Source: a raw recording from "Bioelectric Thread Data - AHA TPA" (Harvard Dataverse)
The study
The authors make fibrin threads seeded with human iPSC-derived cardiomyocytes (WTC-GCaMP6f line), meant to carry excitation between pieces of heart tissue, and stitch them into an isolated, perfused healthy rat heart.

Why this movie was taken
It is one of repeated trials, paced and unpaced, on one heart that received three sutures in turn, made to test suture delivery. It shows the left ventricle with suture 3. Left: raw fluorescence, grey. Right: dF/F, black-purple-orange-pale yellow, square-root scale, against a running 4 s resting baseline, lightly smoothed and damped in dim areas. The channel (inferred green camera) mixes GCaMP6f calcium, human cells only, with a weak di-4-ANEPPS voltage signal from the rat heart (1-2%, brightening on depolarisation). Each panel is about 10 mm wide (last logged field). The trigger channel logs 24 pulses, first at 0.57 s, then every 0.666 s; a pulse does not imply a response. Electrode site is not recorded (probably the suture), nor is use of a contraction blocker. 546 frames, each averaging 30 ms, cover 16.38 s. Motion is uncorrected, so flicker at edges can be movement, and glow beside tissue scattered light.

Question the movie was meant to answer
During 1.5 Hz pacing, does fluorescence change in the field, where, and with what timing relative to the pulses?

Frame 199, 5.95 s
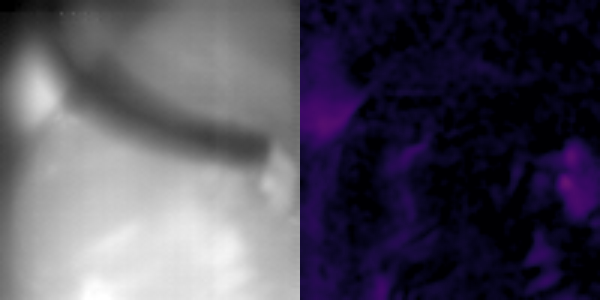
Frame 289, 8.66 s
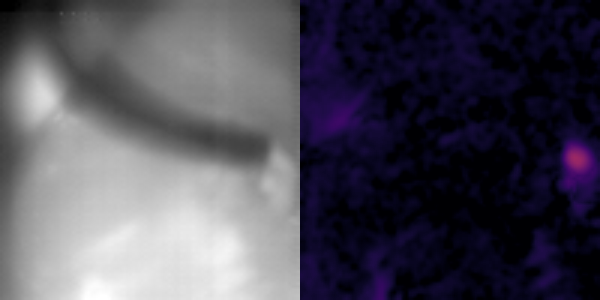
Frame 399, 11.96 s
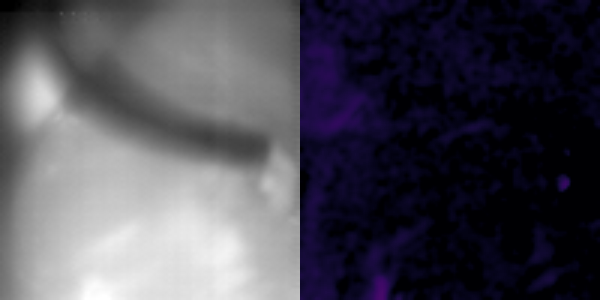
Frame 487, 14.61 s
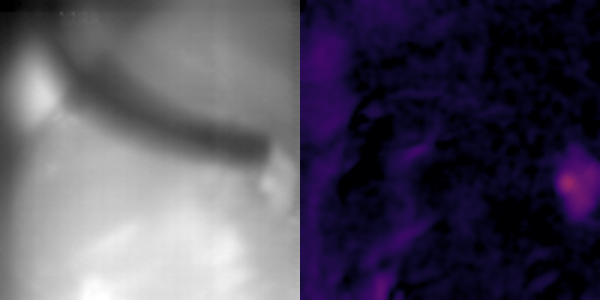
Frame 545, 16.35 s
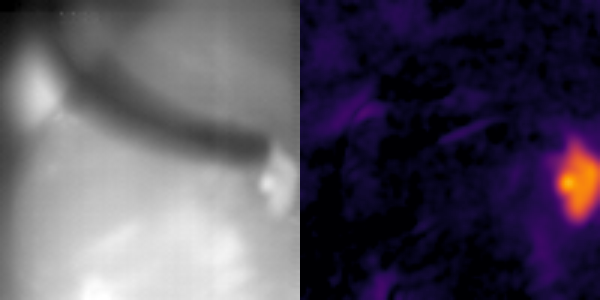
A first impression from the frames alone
Rested, excitable human cells ignore successive rat beats, so refractoriness cannot explain the lack of response. Note 3 left open whether the human cells failed to follow a rat beat because they were refractory or because they were uncoupled. The pauses test this. After the missed pulse at 7.23 s the ventricle flashes at 7.44 and 7.77 s. At 7.45 s the patch is a dark silhouette against a glowing ventricle, and it stays dark at 7.93 s. The second pause contains a flash at 15.75 s and, from the 0.332 s interval, probably one near 15.42 s. The kymograph shows thin flashes near these times only below the patch. The human cells then fire on the next pulse, so they were excitable soon after ignoring the rat. Lack of effective rat-to-human coupling is therefore the likelier reading (inference). A small electrotonic effect could still be hidden, because the display is blank below the running baseline.

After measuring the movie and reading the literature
Rested human cells ignored rat heartbeats
In four paced recordings of one rat heart, a patch of sutured human heart cells gave no full calcium response to any of 25 rat beats that arrived after it had rested, although it usually or always answered electrical pulses after similar rests, so the rat tissue was probably not driving it.

Two needed tests could not be run: no human membrane voltage was recorded, and the stimulus threshold is unknown. The conclusion is therefore about effective excitation, not about absence of contact, and covers one patch on one heart.

The patch beats to the electrode while the rat ventricle keeps its own rhythm of 0.332 s. In the main movie it skips pulses at 7.23 and 15.22 s. Four rat beats fall in the two pauses and 0 of 4 is followed by a human upstroke before the next pulse. The observation is right. The black silhouette itself is a display effect, since the patch falls below its running baseline.

Across the four paced movies, 0 of 25 informative rat beats at least 0.62 s after a human onset was answered. The next human onset is tied to the pulse with 2.3 ms spread and to the rat beat with 122 ms. The patch was excitable by pulses: 41 of 45 captured at 0.49-0.56 s, 27 of 27 at 0.83-0.90 s and 3 of 3 near 1.2 s. Only three of the rat beats come later than 0.90 s; the rest are judged by interpolation. Refractoriness probably makes the pauses, because latency usually lengthens before a skipped pulse and resets after it, but it does not explain silence at 1.03-1.13 s. A rat current weaker than the pulse would still be compatible with junctions.

How small a response could be missed? Injected human transients of 5% were above every real value in 24 of 25 beats, but 2% in only 5 of 25. The mean fitted response is 0.17% (SEM 0.21%) of normal, though all four values in 027 are positive, up to 3.1%. The small one-frame bump has about half the ventricular relative size and is best read as rat light from beneath or beside the patch.

Two measurements lean the other way. At 2 Hz, marginal pulses 0.33-0.36 s after a human beat captured in 3 cases late after a rat beat and mostly failed soon after one (p=0.024, uncorrected, confounded with pacing order); slightly later pulses showed no such difference. At 1 Hz latency varied with rat phase, and about equally with time. A subthreshold influence is open.

Could processing produce the result? The running baseline makes the silhouette but not the missing upstroke, which is absent in the grey panel. Averaging to 30 ms blurs timing and blunts rat flashes, but a human transient lasts many frames and would survive. Scattered light can add a bump, not remove a transient.

The nearest paper, PMC5705709, reached the same conclusion in rat hearts with the same two reporters, weeks after implantation. New here is only the sutured thread and the timing in pauses.

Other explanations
1. Refractoriness. Probably explains the missed pulses and rat beats soon after a human beat: latency lengthens before failure (0.126 to 0.157 s in 025; up to 0.173 s in 024), resets to 0.104 s, and 12 of 33 pulses fail at 2 Hz. Before the second failure in 025 the lengthening is slight (0.127 to 0.133 s). It cannot easily explain the three beats at 1.03-1.13 s. As full explanation: 3%. Relative refractoriness to a weak rat current at 0.62-0.80 s is not excluded.
2. Some contact, but rat current too weak (source-sink mismatch or weak field effect). Fits all data, and the 2 Hz and 1 Hz hints lean this way. 20% as mechanism; functionally still ineffective coupling.
3. Human cells follow every second rat beat, since 0.332 s is half of 0.666 s. Rejected: at 1 and 2 Hz the patch stays locked to pulses and it pauses when a pulse fails. Under 2%.
4. A small human calcium response hidden in the signal. 5% of normal or more per beat is unlikely; 1-2% cannot be excluded, and 027 fits are all positive. 15%. The one-frame bump is best read as rat voltage light from beneath or beside the patch (inference).
5. Rat wave does not reach tissue directly under the patch (local damage, electrode pressure). Tissue left and below flashes normally, but beneath is unseen. 10%.

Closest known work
PMC5705709 (passages opened), nearest: GCaMP6 hiPSC-CM patches on rat epicardium, Langendorff, dual mapping with di-4-ANEPPS. Spontaneous or remotely paced rat activation gave no patch calcium transients while exogenous stimulation did. Same test logic and conclusion. Differs: patch, 3 weeks after implantation, 200-300 um insulating layer; the passages read do not use pauses to address refractoriness. What is left as new: a freshly delivered thread (inferred from the record) and the pause timing, in one heart.
PMC4498815 (passages opened): epicardial hESC patches uncoupled in 6 of 6 detected patches at 4 weeks; intramyocardial grafts coupled 1:1.
PMC12477673 (passages opened): mini-EHTs acutely under rabbit epicardium; periodic entrainment in 1/9 hearts without and 5/6 with contraction, delay 89 ms, field effect proposed. Same acute setting; differs in host, spontaneous grafts and finding some entrainment.
PMC6004416 (not opened; seen): contractile fibrin microthread with hPS-CM in vitro.

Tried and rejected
A slow human response after rat beats, suggested by polynomial baselines: with an exponential decay the mean over 25 beats is 0.17% +/- 0.21% of normal, but the 027 values stay positive, so it is unsupported rather than excluded. The a check fit was flexible and could absorb part of a real in-phase response; a check therefore used injected signals. My earlier detection limit of 1.5% was too optimistic and is replaced by about 5% per beat. A first count suggesting responses to rested beats came from onsets already triggered by pulses; corrected in checks. Exact repeated frames: none found in the decoded main movie, although the record says about 273 distinct. Saturation in the patch is negligible. A second spot above the band flares once in 025 and twice in 027 with rat beat and pulse both near; too few to assign. A closely spaced rat pair near 12.2 s in 023 is unexplained. The 018 suture site shows no slow component, but living human signal is not demonstrated there.

